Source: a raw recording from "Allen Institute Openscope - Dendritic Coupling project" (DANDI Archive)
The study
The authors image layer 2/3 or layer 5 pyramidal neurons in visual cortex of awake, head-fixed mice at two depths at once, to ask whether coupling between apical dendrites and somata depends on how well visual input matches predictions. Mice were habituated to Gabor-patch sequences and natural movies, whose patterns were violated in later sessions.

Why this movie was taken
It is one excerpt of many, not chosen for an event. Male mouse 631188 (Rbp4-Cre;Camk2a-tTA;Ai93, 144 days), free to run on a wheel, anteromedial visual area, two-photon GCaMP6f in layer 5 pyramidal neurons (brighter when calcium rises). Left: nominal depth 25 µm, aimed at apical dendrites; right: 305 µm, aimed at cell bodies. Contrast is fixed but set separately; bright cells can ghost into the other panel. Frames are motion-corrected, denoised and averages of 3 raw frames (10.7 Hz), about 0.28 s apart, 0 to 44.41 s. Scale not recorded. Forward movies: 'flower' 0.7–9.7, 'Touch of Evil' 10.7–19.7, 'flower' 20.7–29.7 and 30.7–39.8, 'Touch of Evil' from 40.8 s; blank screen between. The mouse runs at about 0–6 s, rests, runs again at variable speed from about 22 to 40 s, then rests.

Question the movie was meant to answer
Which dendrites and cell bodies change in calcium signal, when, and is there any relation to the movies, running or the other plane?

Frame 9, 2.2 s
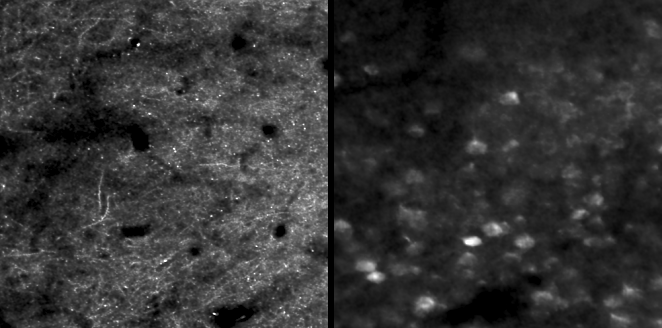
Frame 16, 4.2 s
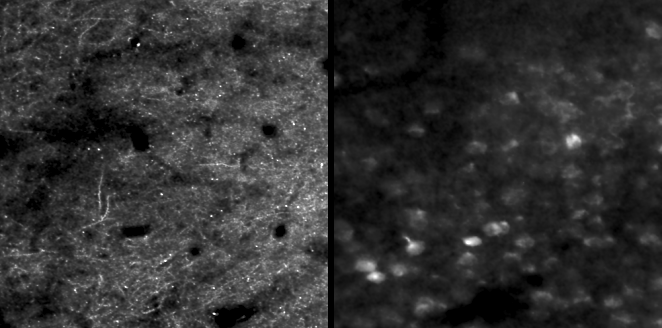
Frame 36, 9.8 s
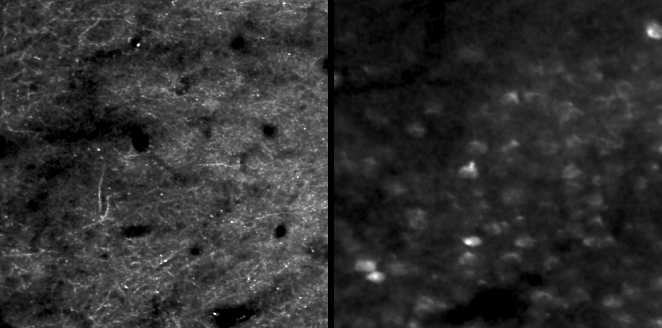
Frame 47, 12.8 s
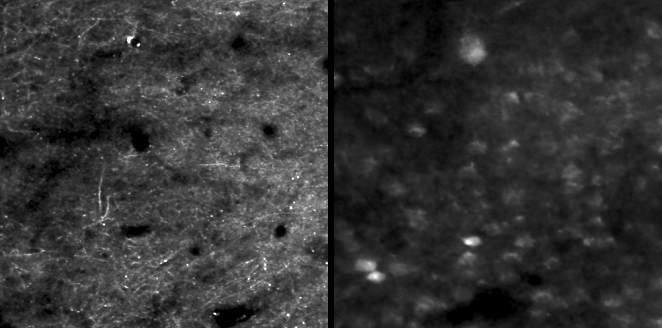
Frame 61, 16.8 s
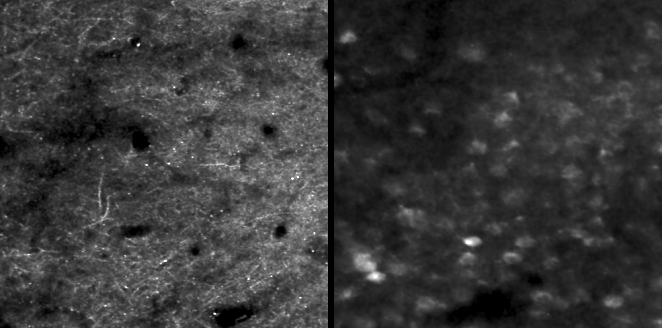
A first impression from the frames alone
Which 'flower' showings match may depend on running at that movie moment, and only for some cells. Onset responders lit at 1.1-1.4 s and 31.3 s (running) but not after the 20.7 s onset (rest). About 5.6 s into the movie the pattern swaps. The neighbour of the bright soma and the soma-process pair lit at 26.3-26.5 s and 36.3-36.6 s (running) but look dim at 6.1 s, as the mouse stopped. The corner soma appears bright at 6.1, 26.5 and 36.6 s, so movie drive at that moment was probably present in all three showings. The matching pair of showings therefore follows running, which a steady drift over showings would not easily explain. Other cells, such as the late-'flower' soma, repeat at rest and while running, so any gating is cell-specific. Running is known to change gain in mouse visual cortex; gating of individual cells at particular movie moments is inference from three showings.

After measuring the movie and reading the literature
Running only partly explains which repeat responses match
When a mouse saw the same film clip three times, four brain cells answered the clip's start only in the two showings when it was running, but later in the clip two of those four answered most strongly as it stopped or rested, so running is linked to the responses but is not a simple on-off switch.

The decisive test, many repeats of the clip with speed, pupil and gaze, cannot be run on this excerpt of 480 of 42277 raw frames. What follows rests on three showings.

Some layer 5 cells in this anteromedial field fire at fixed moments of the 'flower' clip. Coincidences exceed a time-shifted null for showings 1-3 (19, null maximum 11) and 2-3 (13, maximum 9), but only equal it for 1-2 (9 and 9).

The named cells mostly behave as described. Four of four onset structures respond in showings 1 and 3, when the mouse runs, and at about a tenth to a fifth of that in showing 2, at rest (for example 579/69/547). At 5.6 s two of three named cells respond in showings 2 and 3 only; the corner soma answers all three (507/493/638). Registration, saturation, quiet-pixel structure, ROI size and background subtraction do not explain this. Steady drift cannot give the high-low-high onset pattern.

Whether running decides is mixed. For it: across 25 repeatable fields, responses are larger in running than resting showings (r=0.43; P=0.05, the smallest this test can give), also without the onset (r=0.29, P=0.05). Overall activity follows speed (rho 0.78; 30 of 93 ROIs up, 12 down). Against it: speed itself gives r=0.22, P=0.15. The weak showing is the slowest in 8 of 17 fields and the fastest in 5; at 2-5 s it is the slowest in 0 of 4. Half of those eight are the onset cells, which failed together once. Two of the four onset structures later respond most as the mouse stops or rests: the branched process, 355/173/28 at 5.6 s, visible in the images, and a soma, 176/129/4 at 6.8 s. Two further later fields peak at intermediate speed. Two 'Touch of Evil' showings at rest still match (r 0.48, null maximum 0.16).

Other movies settle nothing: 0 of 4 show the swap and none has three showings with changing state. One mouse has more onset responses to 'flower' when running (7 against 1) but more to 'worms' at rest (8 against 4), and no net relation to speed (0.05).

Best reading, inferred: episode-by-episode variability to which behavioural state contributes. Cause was not tested. The parts are in print: repeat similarity that follows pupil and running (PMC9481246), episodic gain-unstable movie responses (PMC8397750), mixed running tuning in AM (PMC8967903). Left open is whether running pushes different episodes of one neuron in opposite directions; two cells here suggest it and cannot show it.

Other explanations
1. Running (or arousal) gates a subset of cells at particular movie moments, as proposed: about 20%. For: onset 4/4, 2 of 3 named cells at 5.6 s, run/rest r=0.43, P=0.05. Against: process 355/173/28; soma 176/129/4; 0 of 4 weak showings match at 2-5 s; speed P=0.15. The four onset cells fail together once, so are nearly one event. Two Touch of Evil showings, both at rest, still match (population r=0.48, null max 0.16), so rest does not abolish movie drive.

2. Non-monotonic speed tuning (best at intermediate speed): about 7%. 2 of the 4 later fields look like this; post hoc.

3. Stimulus history: S2 follows Touch of Evil, S3 follows flower, S1's predecessor unknown. About 5%; not excluded for the onset.

4. Eye position or blink at 20.7 s: about 4%; untested.

5. Drift or bleaching: does not explain high-low-high at onset; showing-order r=0.12.

6. Focus, motion, ROI overlap or background subtraction: below 2%; tested in checks. Averaging 3 raw frames and denoising can smooth amplitudes and timing but would not produce opposite order of showings in neighbouring cells. Excerpting is the real risk: 480 of 42277 raw frames, so the apparent pairings may be chance draws from many repeats.

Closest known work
PMC9481246 (opened at passages), nearest to the finder's idea: responses to repeats of a natural movie are most similar when pupil and running are most similar, across mouse visual areas. Differs: whole-repeat comparison, spikes, not single cells at single movie moments.

PMC8397750 (opened at passages), nearest to my reading: V1 movie responses are episodes stable in time and unstable in gain, and the episode is the unit of fluctuation. Differs: V1, across weeks; it says whether behaviour contributes to heterogeneous gain within one neuron is not clear.

PMC8967903 (opened at passages): AM, Rbp4 layer 5 included; positive, negative and non-monotonic running tuning, net negative in AM, higher reliability when running. Differs: pooled over stimuli.

PMC9020820 (opened at passages): dLGN movie responses keep temporal features between run and sit, with higher rates and lower reliability when running. Differs: thalamus.

PMC6974354 and PMC12796763 seen as abstracts only. Left as new: only the possible opposite effect of state on different episodes of one AM neuron, unproven here.

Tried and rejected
Population similarity by movie bin, bootstrapped over cells: for the claim, S1-S3 highest at 0-2 s (0.28 vs 0.16, 0.23) and S2-S3 highest at 5.1-6.5 s (0.41 vs 0.27, 0.24); against it, S1-S3 highest at 4-5.1 s (0.45) and 6.5-9 s (0.40) despite mismatched running. Not separable, and cells are not independent.

Reliability across mice (run/run 0.36, V1 rest/rest 0.12, worms rest/run -0.07): dropped, mouse and area confounded.

My first draft said three of four onset responders reverse and put gating at 12%. A check narrows that to two of four and adds a run/rest association at the floor of its test, so gating was raised to 20%. The 5 cm/s split was one choice, made after the speed test; S3 is above it throughout, so it largely compares resting showings with S3.

Flower-specific onset versus any onset while running: not separable, both Touch of Evil onsets fall at rest; the onset responders checked are silent there.

Z-motion, drift, saturation, ROI overlap and background subtraction rejected as causes.

